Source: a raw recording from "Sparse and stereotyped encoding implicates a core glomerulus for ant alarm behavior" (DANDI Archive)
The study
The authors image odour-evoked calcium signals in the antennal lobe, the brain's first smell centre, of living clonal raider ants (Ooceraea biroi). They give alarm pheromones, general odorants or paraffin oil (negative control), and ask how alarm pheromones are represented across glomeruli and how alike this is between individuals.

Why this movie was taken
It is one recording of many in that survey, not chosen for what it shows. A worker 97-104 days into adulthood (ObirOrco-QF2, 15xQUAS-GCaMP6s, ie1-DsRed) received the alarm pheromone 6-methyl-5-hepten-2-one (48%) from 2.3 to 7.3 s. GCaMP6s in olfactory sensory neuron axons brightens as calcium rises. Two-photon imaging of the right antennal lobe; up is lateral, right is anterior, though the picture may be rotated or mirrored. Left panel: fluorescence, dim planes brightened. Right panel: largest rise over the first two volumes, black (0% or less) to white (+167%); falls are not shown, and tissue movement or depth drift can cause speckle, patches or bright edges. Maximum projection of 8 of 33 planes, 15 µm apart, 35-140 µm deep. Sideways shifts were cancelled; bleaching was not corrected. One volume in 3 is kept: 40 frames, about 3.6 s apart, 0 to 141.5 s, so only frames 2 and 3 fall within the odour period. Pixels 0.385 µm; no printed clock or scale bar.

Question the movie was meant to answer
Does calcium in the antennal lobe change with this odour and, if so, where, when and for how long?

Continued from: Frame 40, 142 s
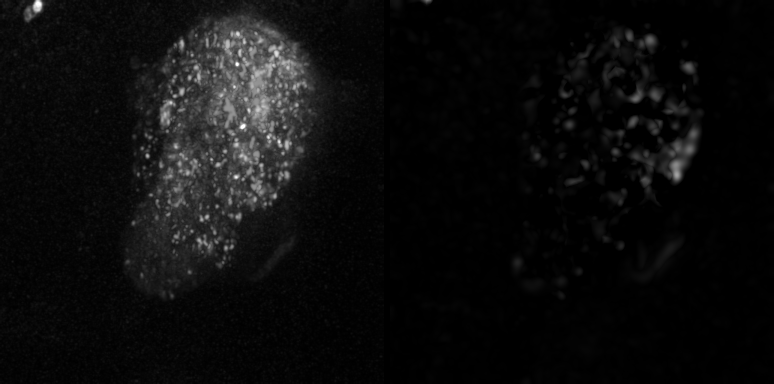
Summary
Olfactory sensory neurons expressing the same receptor generally converge on one glomerulus; when they fire, calcium enters their terminals and drives transmitter release, and GCaMP6s reports this input. At 0 s the resting lobe shows bright axon patches and puncta. A compact rise appears beside one patch by 7 s, late in the odour pulse, and strengthens while rises elsewhere drain away; it is still present at 18 s. From 22 s the brain probably shifts repeatedly in depth or tilts, carrying different axons into the sampled planes. Lobe-wide rises peak near 22, 33, 47, 54–58, 69, 80, 91, 102–105, 123 and 131–134 s, often while puncta disappear or structures outside the lobe change; a general gain in firing would not cause this exchange. A crescent and a spot at the lobe's margin repeatedly take the same shapes with the movement, favouring fixed axonal tissue. The first site's horseshoe also returns with it, but weakens over about 100 s relative to the rest of the lobe. At 142 s, rises are modest and the marginal spot remains stretched along the edge.

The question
Probably yes, at one glomerulus-sized site, with moderate confidence. Its terminals appear to gain calcium by 7–11 s, stand five to six times above the lobe-wide level from 11 to 40 s, fall to two to three times at 62–105 s, and are near that level from 109 s. Lobe-wide disturbances of similar strength accompany a rise of about 60% there at 22 s but only about 10% at 127 s, so movement alone does not predict it. In another recording of this odour in this ant, a site of the same shape and relative position rises strongly from about 10 s and stays high to its end at 47 s. Other work in this ant finds that alarm pheromones recruit few glomeruli (PMC11265976). The exact onset, peak and duration remain uncertain because the site adjoins tissue bright at rest, depth keeps changing and lasting displacement could mimic a decline. The wider patchwork at 4 and 7 s is doubtful because the outside strand brightens with it, and later lobe-wide rises have no secure link to the odour. Two retained frames within the pulse cannot exclude a brief, weak or motion-masked response elsewhere.

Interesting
First, a bright ring-like mid-lobe patch at 0 s fades to lose about a quarter of its signal relative to the lobe by 22 s, among the largest losses anywhere, and does not fully recover. Its terminals may have lost raised resting calcium, perhaps through odour inhibition or the end of spontaneous firing; a smaller fade occurs there in the other recording of this odour. Lasting displacement is also possible, so confidence is low. Depth-aligned full volumes, compared with paraffin oil trials, would test this.

Second, the marginal spot appears at 33 s and never returns to baseline, although its shape follows the movement. Displaced axonal swellings are likely; sustained calcium is less so. A calcium-insensitive label in the same axons would separate these.

Third, the lobe alternates between recurring configurations, and the narrower half sometimes changes first, as at 120 s. Muscle contraction or haemolymph pumping might deform it. Movement is fairly likely; its cause is unknown. Faster imaging alongside muscle or haemolymph recordings, and reversible muscle paralysis, could identify it.

